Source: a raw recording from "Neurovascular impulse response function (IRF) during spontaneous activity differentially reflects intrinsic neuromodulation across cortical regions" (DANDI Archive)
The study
The authors use widefield imaging of dorsal cortex in awake, head-fixed mice to ask how spontaneous neuronal activity relates to blood-volume and oxygenation changes, and whether neuromodulators affect that relation. Single cells are not resolved.

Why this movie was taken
It is one of many resting-state runs, with no stimulus, and was not chosen for its content. Female Thy1-jRGECO1a mouse with EEG electrodes, windows over both hemispheres, anterior up (possibly rotated or mirrored). Left: neuronal calcium (jRGECO1a). Middle: norepinephrine (GRAB-NE). Right: total haemoglobin from reflectance (dilating vessels brighten). Grey is change from each pixel's clip median, so constant differences are removed; black to white is -7.4 to +12.9% dF/F, -4.6 to +3.4% dF/F and -2.0 to +4.3 uM. Fluorescence was corrected for haemoglobin absorption, but vessel artefacts can remain; motion and bleaching were not corrected here. 181 frames cover 0 to 54 s of a longer run, 0.3 s apart; middle and right panels have every second frame interpolated. Smoothed and masked; no spatial scale. Recorded separately: pupil about 33% of eye diameter at the start, about 25% at the end (recording median 33); whisking and body movement mostly near or below their medians.

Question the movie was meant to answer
How do spontaneous calcium, norepinephrine and blood-volume signals vary over time and across cortex, and how are they related?

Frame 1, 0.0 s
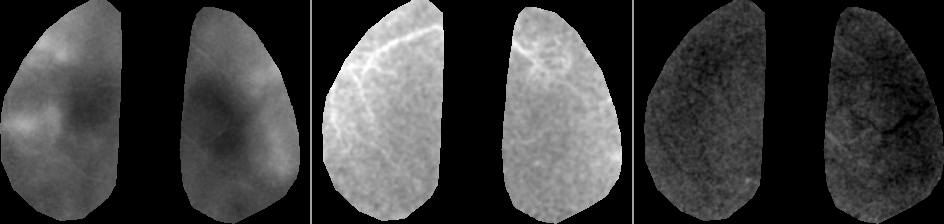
This is the dorsal cortex of an awake mouse at rest, where three linked systems are being read together. Thy1-driven jRGECO1a reports calcium in excitatory, mostly pyramidal neurons, pooled over many cells and their processes. GRAB-NE reports extracellular norepinephrine, which in cortex comes from widely branching locus coeruleus axons and generally follows arousal. Total haemoglobin reports blood volume, which in other work usually rises a second or so after local activity as arterioles dilate, while norepinephrine can constrict them. With no stimulus, the run asks how these signals covary.

At the start, cortical activity is regional: calcium is raised in lateral patches of one hemisphere, probably somatosensory, and along a broader lateral band in the other, while medial territory on both sides sits below its own median. This rough symmetry fits callosal and shared thalamic coupling. Norepinephrine is moderately above its median nearly everywhere, as expected from diffuse release, and the pupil is wider than it will be at the end, so arousal is probably somewhat higher now. The bright branching vessels in that channel are more likely residual haemoglobin artefact than release. Blood volume is below its median across both hemispheres, including a dark surface vessel, consistent with constricted vessels, though one frame cannot identify the cause.

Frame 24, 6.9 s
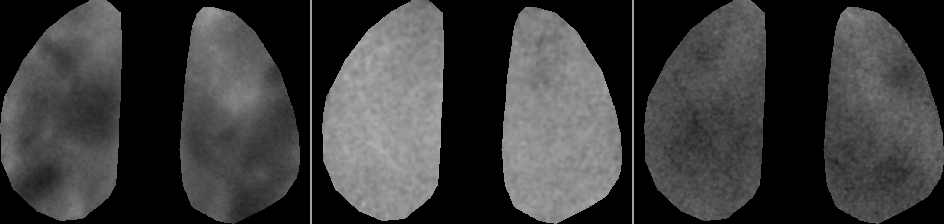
Cortical excitatory networks alternate between brief activation and quiet, with matching lateral territories in the two hemispheres often changing together. Calcium surges along both anterolateral cortices at 2.4 s, flashes in paired posterior foci at 3.9 s, falls well below median in lateral patches by 4.5 s, then rebounds along both lateral edges at 5.7 s. By 6.9 s the pattern is weaker and less symmetrical. Callosal and shared thalamic input probably coordinate these swings, which fits quiet rest.

Norepinephrine changes nearly uniformly: it dips at 2.4 s, recovers at 3.6 s and then settles lower, while blood volume does roughly the opposite and ends less depressed than it began. That fits noradrenergic constriction easing, but vessels in the norepinephrine channel flip between bright and dark, so residual haemoglobin or motion artefact could produce part of this inverse relation. One lateral cortex still has low blood volume at 5.7 s, but it was lowest there at 3.6 s, before the deep calcium trough of 4.5-4.8 s. It is therefore mainly the slowly recovering remnant of a brain-wide dip, and no local neurovascular coupling can be claimed yet.

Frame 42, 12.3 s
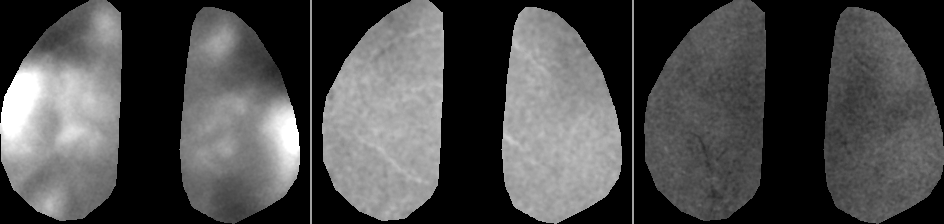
Cortical excitatory networks now alternate between anterior and lateral territories, with stronger swings than before. Paired anterior foci, probably frontal motor cortex, activate at 7.8-8.7 s. Lateral cortex, probably somatosensory, then surges in both hemispheres to the top of the calcium range at 9.0-9.9 s and falls far below median by 10.5 s as anterolateral cortex fires. The anterior foci return at 11.1-11.4 s while lateral and central cortex are low, and by 12.3 s the lateral surge recurs as strongly as before. The mirrored timing supports callosal or shared thalamic drive. Recorded whisking is below its median, so rebound after synchronized withdrawal of firing is more likely than movement.

Blood volume is lowest at 9.6 s, when norepinephrine is raised, then rises to a peak at 10.8 s in both hemispheres, including branching vessels and the lateral cortex that fired. That delay of 1-1.5 s fits arteriolar dilation after the first lateral surge. Norepinephrine reaches its low only at 11.4 s, after the blood-volume peak, so falling noradrenergic tone cannot by itself have timed the dilation; dark vessels suggest residual haemoglobin also contributes. Blood volume has not yet clearly risen over the 12.3 s lateral surge, as expected if dilation lags activity.

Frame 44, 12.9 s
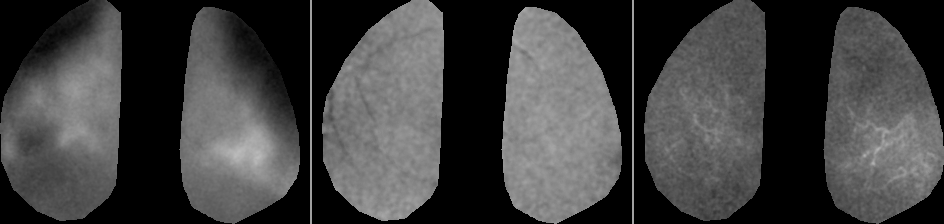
Cortical excitatory networks end the lateral surge within about 0.6 s, and blood volume begins to rise locally. In one hemisphere, lateral calcium shrinks to a rim by 12.6 s and is largely gone by 12.9 s. In the other, activity spreads inward from the lateral edge and persists as a posterior-central focus, probably in posterior somatosensory or association cortex. Anterolateral cortex falls well below its median on both sides, so the withdrawal of firing is bilateral even though the remaining activity is not.

Branching surface vessels brighten around that persistent focus, more faintly in the opposite hemisphere, where the lateral peak had been stronger. Branch-specific brightening fits arteriolar dilation after the surge, so coupling may depend on duration and site as well as peak calcium. The smooth 12.9 s frame appears interpolated, leaving onset uncertain.

Norepinephrine declines slightly and diffusely; eased constriction could help, but its vessels switch from bright to dark, suggesting residual artefact.

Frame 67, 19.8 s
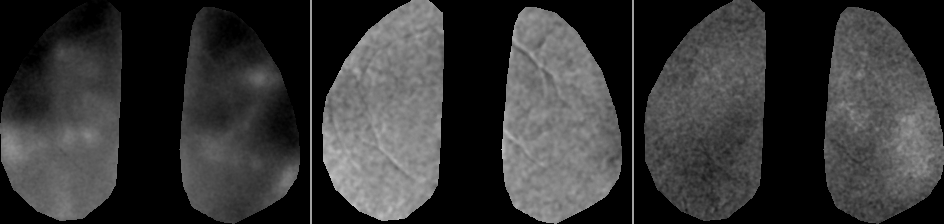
Cortical excitatory networks move from regional activation into broad quiet, rebound, then quiet again. Mirrored lateral patches are active at 13.2 and 15.3 s, and calcium falls across much of both hemispheres at 16.2 s. At 16.8 s one hemisphere's posterior half is deeply silent while anterior cortex has recovered on both sides, and by 17.4 s the return is general. Compact, mirrored frontal foci fire at 18.0 s, lateral cortex follows, strongly in one hemisphere at 18.3-18.9 s, and calcium is low again at 19.8 s except for small, partly paired foci. Such shared withdrawal and return fits synchronized quiet wakefulness, probably through common thalamic and callosal drive.

The dilated vessels outlast the posterior-central calcium focus: they remain bright at 14.1 s and fade by 15.3 s, supporting delayed coupling. The weaker hemisphere's vessels brighten further meanwhile, so the earlier asymmetry was partly timing. At 18.0 s a central branch and the cortex ahead of it dilate in one hemisphere, after the anterior recovery there rather than because of the simultaneous frontal foci. By 19.8 s blood volume has risen by about 0.8 uM over the lateral cortex that fired at 18.3-18.9 s, about a second later.

Norepinephrine is slightly raised at 16.2-17.4 s and dips at 18.6 s as blood volume recovers. Constriction could contribute, but vessel-shaped changes in this channel keep artefact likely.

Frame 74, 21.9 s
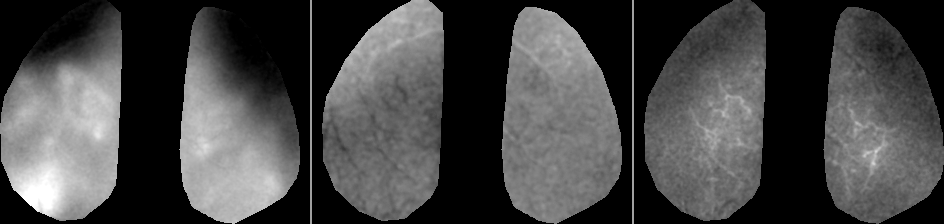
Cortical excitatory networks shift from lateral activity to a strong, bilateral medial-central surge, and arterioles there appear to respond within about a second. Mirrored lateral bands are active at 20.1 s. By 21.0 s matched central territories, probably limb sensorimotor cortex, dominate, consistent with callosal or shared thalamic drive. Activity then spreads posterolaterally. Posterior cortex, probably visual, drops bilaterally at 21.6 s and rebounds by 21.9 s, far more strongly in one hemisphere, while anterior cortex stays suppressed. This resembles brief synchronized silence followed by rebound firing.

Fine branching vessels brighten between 21.0 and 21.6 s and strengthen through 21.9 s in both hemispheres, overlapping the surge and extending behind it. This is the clearest sign so far of activity-linked dilation, though the small central foci at 20.1-20.7 s may have started it. The posterior rebound is too recent to have caused it.

Norepinephrine falls mainly in the central and posterior part of one hemisphere, with dark vessels. Blood volume has risen almost equally on the two sides, by roughly 1.5 uM from its earlier level, yet the norepinephrine signal falls about twice as far on one. Residual haemoglobin absorption could explain that only if it were corrected less well there. In a control mouse with a norepinephrine-insensitive sensor, regional fluorescence instead rises with blood volume. Neither artefact nor a locally lower norepinephrine level can be excluded.

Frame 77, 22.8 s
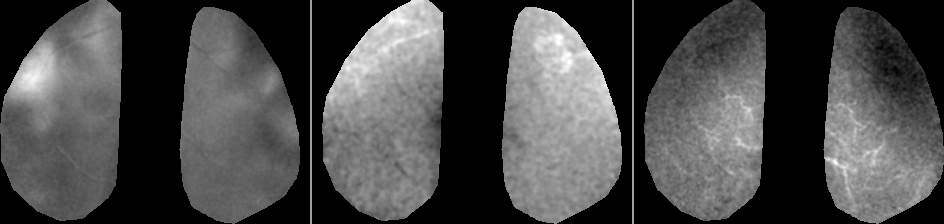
Cortical excitatory networks end the central and posterior surge within about 0.3 s, and activity shifts laterally, then forward. At 22.2 s, central territories fall below their median while mirrored lateral bands are active. By 22.8 s, posterior cortex is near median and an anterolateral focus fires strongly in one hemisphere, with only a small counterpart opposite. That region was suppressed until 22.5 s, so rebound from synchronized silence is plausible, with weak callosal matching.

The arteriolar response outlasts calcium: fine central branches stay bright, and larger vessels near the posterior midline brighten in both hemispheres by 22.8 s. Dilation conducted to feeding arteries could explain this spread. Blood volume has not risen over the new anterolateral focus, as expected this early.

Norepinephrine falls in both hemispheres at 22.2 s, then rises widely, most in anterior cortex where blood volume is low. It also recovers posteriorly while blood volume stays raised, so residual haemoglobin alone cannot easily explain it; some real release is possible.

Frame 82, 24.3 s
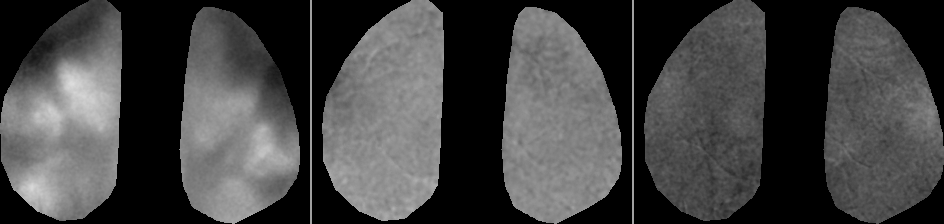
Cortical excitatory networks pass from one-sided anterolateral firing through a brief central silence into a strong bilateral lateral surge. The anterolateral focus collapses by 23.1 s, and medial-central calcium falls at 23.4 s, more deeply in the same hemisphere. Mirrored lateral territories, probably whisker or face somatosensory cortex, then activate broadly from 23.7 s and reach the top of the range at 24.0 s, with weaker paired frontal foci. By 24.3 s anterolateral cortex is below its median, while central and posterolateral patches are active on both sides. Common thalamic drive with callosal coupling is plausible; recorded whisking stays near its median, so movement is a less likely driver.

The dilated central vessels stay bright through the calcium trough, then fade by 24.0 s, about 3 s after their surge, supporting a slow, transient vascular response. Blood volume rises only faintly over one lateral cortex at 24.3 s, perhaps the start of dilation there.

Norepinephrine's anterior excess vanishes as the opposite blood-volume gradient flattens. The excess had appeared between 22.2 and 22.8 s with almost no change in anterior blood volume, so a brief release that then decays is as plausible as residual haemoglobin.

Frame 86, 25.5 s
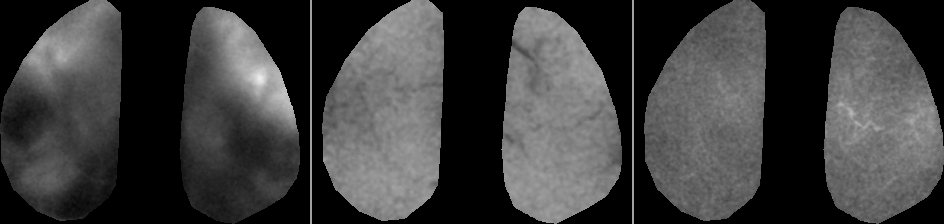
Cortical excitatory networks switch rapidly between quiet and bilateral activation, and the vascular response to the preceding surge develops. Calcium drops widely by 24.6 s, deepest in one lateral cortex, then peaks in mirrored lateral foci at 24.9 s. It collapses again by 25.2 s, and by 25.5 s activity has shifted to anterolateral cortex, much more strongly in one hemisphere, while posterior territories are low on both sides. This alternation resembles delta-like synchronized firing and silence, although 0.3 s sampling could alias a faster rhythm.

Lateral blood volume rises by about 1 uM by 24.6 s in one hemisphere, 0.6-0.9 s after the lateral surge, but hardly changes in the other, although both fired to the top of the range. A branching central vessel then brightens by 25.2 s on the dilating side, following the central activity at 24.3 s and probably reflecting arteriolar dilation. Calcium there was stronger in the opposite hemisphere, where blood volume rises only diffusely, so dilation does not simply scale with local calcium.

Norepinephrine dips in both lateral cortices, but deepest on the side where blood volume barely rises. Absorption by extra haemoglobin cannot easily explain that. The deeper dip is where calcium is also lowest, so a local fall in release or another artefact, such as motion, remains possible.

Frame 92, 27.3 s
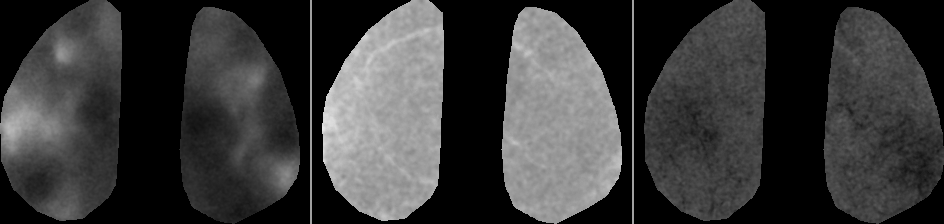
Cortical excitatory networks fall silent laterally in both hemispheres, then rebound, while blood volume drops across the cortex. Calcium in one lateral territory stays well below its median from 25.5 to 26.4 s, joined by a shallower trough opposite by 26.1 s. A small focus breaks the deeper silence at 26.7 s, anterolateral cortex fires on both sides at 27.0 s, and by 27.3 s activity has shifted to that lateral cortex and a posterolateral focus opposite. Rebound from a hyperpolarized down-state is plausible, with looser bilateral matching than earlier.

The dilated central vessel fades by about 26.4 s. Blood volume then falls furthest over lateral and central-lateral cortex, near the preceding calcium troughs, suggesting that vessels also follow reduced activity after about a second. The new firing is too recent to reverse this.

Norepinephrine rises almost everywhere by 27.0 s, so noradrenergic constriction could deepen the fall. Yet its vessels flip from dark to bright between 26.4 and 27.0 s, so residual haemoglobin artefact again probably inflates the rise.

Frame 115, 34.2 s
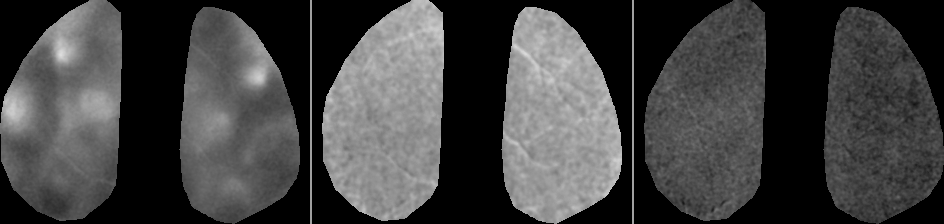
Cortical excitatory networks keep alternating in anterolateral cortex, then recover from posterolateral to frontal territories. Anterolateral cortex fires on both sides at 27.6 s, falls silent at 28.5 s as medial-central cortex quiets, fires again in mirrored frontal foci at 29.4 s and, more weakly, at 30.0 s, and is deeply silent at 30.6 s. Posterolateral cortex then fires in both hemispheres by 31.8 s, as a ring in one. Mirrored frontal foci, probably motor cortex, flash at 33.0 s, fade, and flash again at 34.2 s, joined by paired medial-central foci and a one-sided lateral focus. Such brief repeated co-activation fits rebound with callosal or thalamic coupling.

Blood volume rises by more than 1 uM in medial-central cortex at 28.8 s on both sides, within a second of firing there at 27.9-28.2 s. It rises again by 33.0 s over the lateral and posterolateral territories active around 31.8 s and fades by 34.2 s, supporting dilation delayed by about a second. The 27.3 s posterolateral focus had no such response, so coupling varies.

Norepinephrine peaks broadly at 30.6 s as blood volume reaches a widespread low. A release burst with constriction is possible, but patterned vessels and the local dip under dilation at 33.0 s point to some residual haemoglobin artefact. Later paired dark and bright vessel edges suggest motion.

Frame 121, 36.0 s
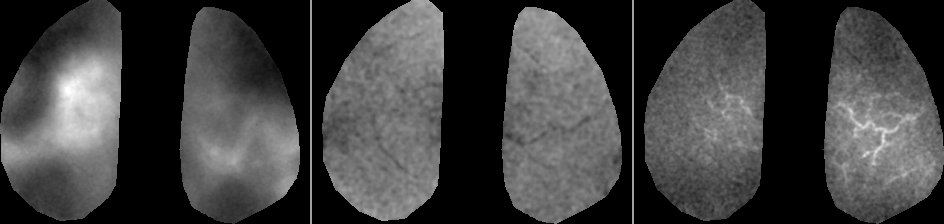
Cortical excitatory networks swing rapidly between hemispheres and territories, and repeated central activation is followed by an arteriolar response as strong as any so far. Central calcium drops at 34.5 s, surges bilaterally at 34.8 s and falls unevenly by 35.1 s: one hemisphere has a deep lateral trough while the other remains active posterolaterally. The silent lateral cortex rebounds at 35.4 s, then activity shifts centrally. By 36.0 s that hemisphere's medial-central cortex is near the top of the range, opposite a weaker central-posterior band. Down-state rebound with loose callosal or thalamic coupling is plausible.

Fine central branches brighten by 35.4 s, about 0.6 s after the bilateral surge, and strengthen through 36.0 s. The response is larger opposite the stronger late calcium signal, so vascular anatomy or earlier activity probably matters.

Norepinephrine rises over most of the cortex, with brighter anterior patches near the earlier frontal foci, peaking around 34.8-35.4 s, then falls broadly. Release is possible, but dark vessels over the dilation again implicate residual haemoglobin.

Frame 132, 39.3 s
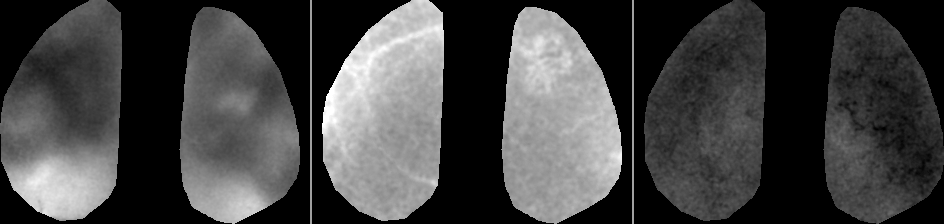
Cortical excitatory networks move from medial-central firing through brief lateral activation into a strong bilateral posterior surge, while the central dilation matures and reverses. Medial and posterior cortex fires on both sides at 37.2 s as anterolateral cortex falls silent. The anterolateral edges rebound by 38.1 s, more strongly in one hemisphere, and by 39.3 s mirrored posterior territories, probably visual, dominate. Shared thalamic or callosal drive is plausible.

The weaker hemisphere's arterioles brighten strongly by 36.6-37.2 s, about a second after its large central surge, so the asymmetry at 36.0 s was partly timing. Both responses fade by 38.7 s. At 39.3 s vessels opposite fall below median, suggesting constriction or undershoot; blood volume drops even over the lateral cortex active at 38.1-38.7 s, so local activity alone does not set vessel tone.

Norepinephrine climbs from its 36.6 s low to a broad high. Release could aid constriction, but vessels shift from dark branches over the dilation to a bright anterior-lateral pattern, so residual haemoglobin probably contributes substantially.

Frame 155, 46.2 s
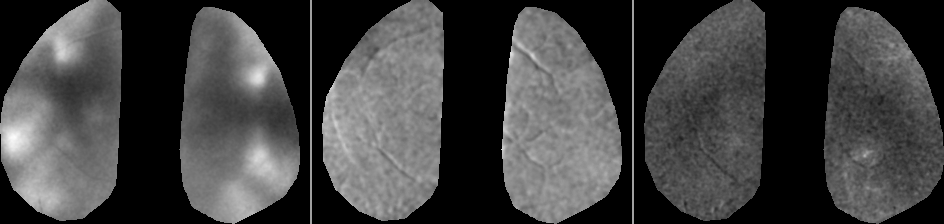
Cortical excitatory networks keep passing activity between paired territories. The posterior surge gives way to anterolateral firing by 40.5 s, stronger in one hemisphere, then to small mirrored frontal foci at 41.7 s. Posterolateral bands follow at 42.6 s while anterolateral and posterior cortex are low. After a weaker phase, both lateral cortices fire strongly at 45.0 s around a deep medial trough. The same frontal foci return at 45.9-46.2 s, suggesting a recurring callosal or thalamocortical circuit.

Central arterioles, dilated around 36-37 s, stay below median through 41.7 s and recover by 42.6 s. Norepinephrine had already fallen by 40.5 s, so post-dilation undershoot or slow-decaying constriction is plausible. Anterolateral blood volume recovers earlier, passing its median by about 41 s, most strongly in one hemisphere, which fits dilation after the 40.5 s firing. Small paired posterior-central calcium foci at 45.0-45.6 s precede a compact blood-volume rise at the matching site in one hemisphere at 46.2 s, fitting local dilation. The 45.0 s lateral surge and earlier posterior surge show no clear response, so coupling remains site-dependent.

Norepinephrine then fluctuates only slightly; paired bright and dark vessel edges indicate motion rather than release.

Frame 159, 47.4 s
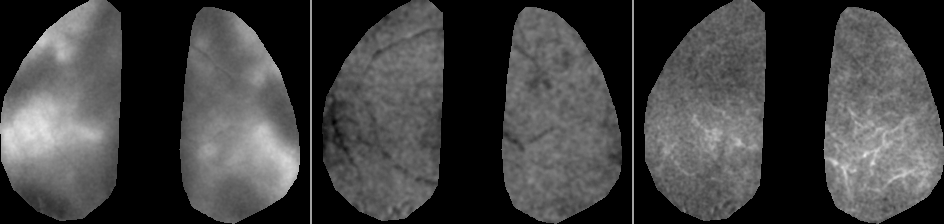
Cortical excitatory networks pass through a brief lateral silence into one of the strongest bilateral surges of the run, while arterioles dilate behind it. As the frontal foci weaken at 46.5 s, lateral calcium drops on both sides and paired medial-central patches fire. Both lateral cortices, probably somatosensory, then reach the top of the range at 46.8 s as posterior cortex falls. The surge collapses by 47.1 s, leaving a lateral-to-central band that is stronger in one hemisphere. Rebound from a shared down-state, with thalamic or callosal coupling, is plausible.

Central and posterior vessels brighten mainly between 46.8 and 47.4 s, within about a second of the medial-central firing. The response grows around the earlier compact focus and is much larger opposite the stronger calcium, so prior activity, conducted dilation or vascular anatomy probably shapes it. The lateral peak is too recent to judge.

Norepinephrine falls broadly. Reduced release could ease constriction, but dark vessels suggest residual haemoglobin, although the deepest lateral drop does not match the strongest dilation.

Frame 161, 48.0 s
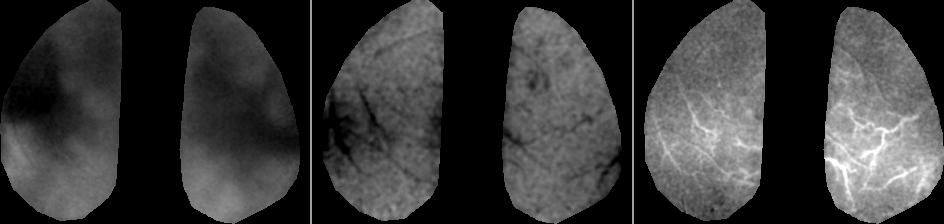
Cortical excitatory networks fire in sequence from lateral to medial territory and then go quiet, while the arteriolar response to the preceding burst keeps growing. By 47.7 s a strong, mirrored medial and posterior calcium surge replaces the lateral band as frontal and much of lateral cortex drop. By 48.0 s it has collapsed, leaving most of the cortex low and one lateral territory deeply silent, next to a small posterolateral remnant. A shared down-state following synchronized firing is plausible. Residual haemoglobin cannot easily explain the trough, which is deepest away from the strongest dilation.

Central and posterior arterioles brighten steadily in both hemispheres, still more in the same one, and lateral branches now join opposite, about 1.2 s after the lateral peak that was too recent to judge before. Dilation began before the medial surge, so earlier firing must have started it.

Norepinephrine changes little between vessels, but dark branches deepen, several matching dilating ones, which favours haemoglobin absorption over reduced release.

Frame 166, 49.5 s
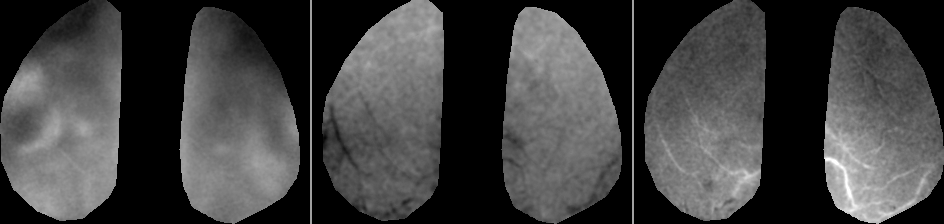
Cortical excitatory networks rebound from the shared silence with a bilateral posterior surge, then pass activity forward and inward while the central arterioles recover. At 48.3 s posterior cortex, probably visual, fires near the top of the range as frontal cortex falls deeply silent on both sides. The surge collapses within 0.3 s, and roughly mirrored lateral foci follow by 48.9 s, stronger in one hemisphere. Opposite, lateral cortex then drops as activity moves medially, leaving an arc around a shrinking trough at 49.5 s. Rebound spreading around locally silent tissue is plausible, with loose callosal or thalamic matching.

Central branches peak around 48.3-48.6 s and fade by 49.5 s, while larger posterior-medial vessels stay bright. Conducted dilation, venous filling or the posterior surge could sustain them. Anterior blood volume falls after the frontal silence, consistent with reduced activity.

Norepinephrine rises first anteriorly, mirroring that fall, then more widely as the dilation fades. Release and constriction could contribute, but dark posterior vessels favour substantial residual haemoglobin.

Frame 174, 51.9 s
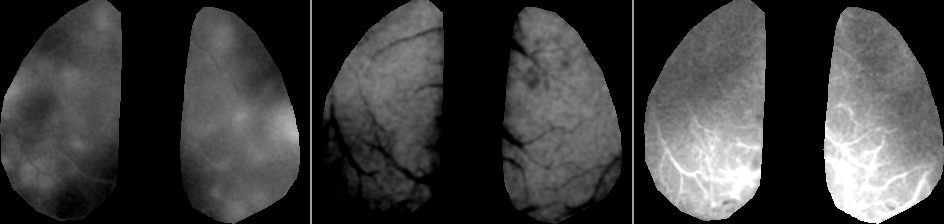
Cortical excitatory networks fire a series of exceptionally broad bilateral volleys, followed by the strongest, most widespread blood-volume rise of the run. At 49.8 s posterior and medial calcium reaches the top of the range in both hemispheres while anterolateral cortex lags. It collapses by 50.1 s, when only mirrored frontal foci remain, and the posterior volley returns at 50.4 s. A third follows at 51.3 s, strongest in one hemisphere, after a medial-central silence at 51.0 s. This resembles repeated synchronized up- and down-states with shared thalamic or callosal drive. Recorded whisking and body movement are slightly raised during 50-52 s, so a small fidget may contribute to the later volleys and dilation; the first volley precedes that window.

Blood volume dips slightly first, then rises between 50.4 and 51.0 s and climbs through 51.9 s over the same posterior and central cortex. Arterial branches and the tissue between them both brighten, suggesting that smaller vessels fill too. The delay of about a second, and the spatial match, strongly support neurovascular coupling.

Norepinephrine falls from 50.4 s, slightly before blood volume rises, and then further. Lower release could ease constriction and would fit the smaller pupil, but sharp dark vessels show residual haemoglobin too. Calcium in the darkest posterior corner was at the top of the range at 51.3 s, with blood volume already high, so its plunge by 51.9 s is mainly neuronal silence.

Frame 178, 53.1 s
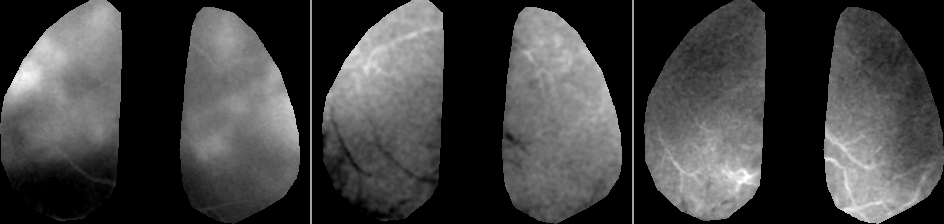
Cortical excitatory networks go through a broad, lopsided silence and rebound as the large dilation recedes. At 52.2 s calcium falls across most of one hemisphere and posteriorly in the other, which stays active centrally. The silent lateral cortex, probably somatosensory, then surges near the top of the range at 52.5 s and spreads medially by 52.8 s, when a smaller lateral focus fires opposite. By 53.1 s activity has moved to the anterolateral edge. Down-state rebound with weak callosal matching is plausible.

Posterior calcium in that hemisphere recovers at 52.8 s, then plunges again as blood volume falls, so these troughs mainly reflect neuronal silence.

Blood volume peaks around 52.2 s, about 2.4 s after the first broad volley and 0.9 s after the last, then fades; only larger posterior vessels stay bright. The height and lateness of this peak fit responses to successive volleys adding together. No rise follows the lateral surge yet.

Norepinephrine recovers most anteriorly, where blood volume is lowest and vessels flip to bright. Release could aid constriction, but this mirror pattern is also what residual haemoglobin would give.

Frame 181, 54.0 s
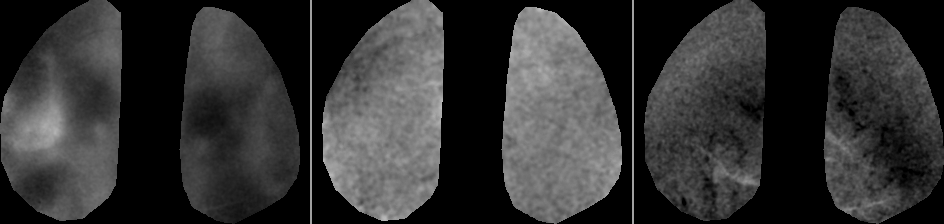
Cortical excitatory networks end the clip with another fast, bilateral alternation, as arterioles go from dilated to below baseline. At 53.4 s mirrored anterolateral territories fire strongly around a deep central silence, with separate posterior foci on both sides. This ends by 53.7 s, leaving small frontal and lateral foci. The posterolateral trough in one hemisphere then gives way to a central-lateral patch at 54.0 s, while medial-central cortex falls on both sides and most of the opposite hemisphere is quiet. Rebound after a local down-state is plausible.

Blood volume keeps falling, and by 54.0 s central branches are dark, with only posterior vessels still faintly bright. Post-dilation undershoot and the central silence could both contribute. The 52.5 s lateral surge still shows no clear dilation, so coupling remains selective.

Norepinephrine peaks anteriorly at 53.4 s, then flattens. Blood volume falls furthest centrally rather than beneath that peak, which argues against local noradrenergic constriction, although a delayed diffuse effect remains possible.

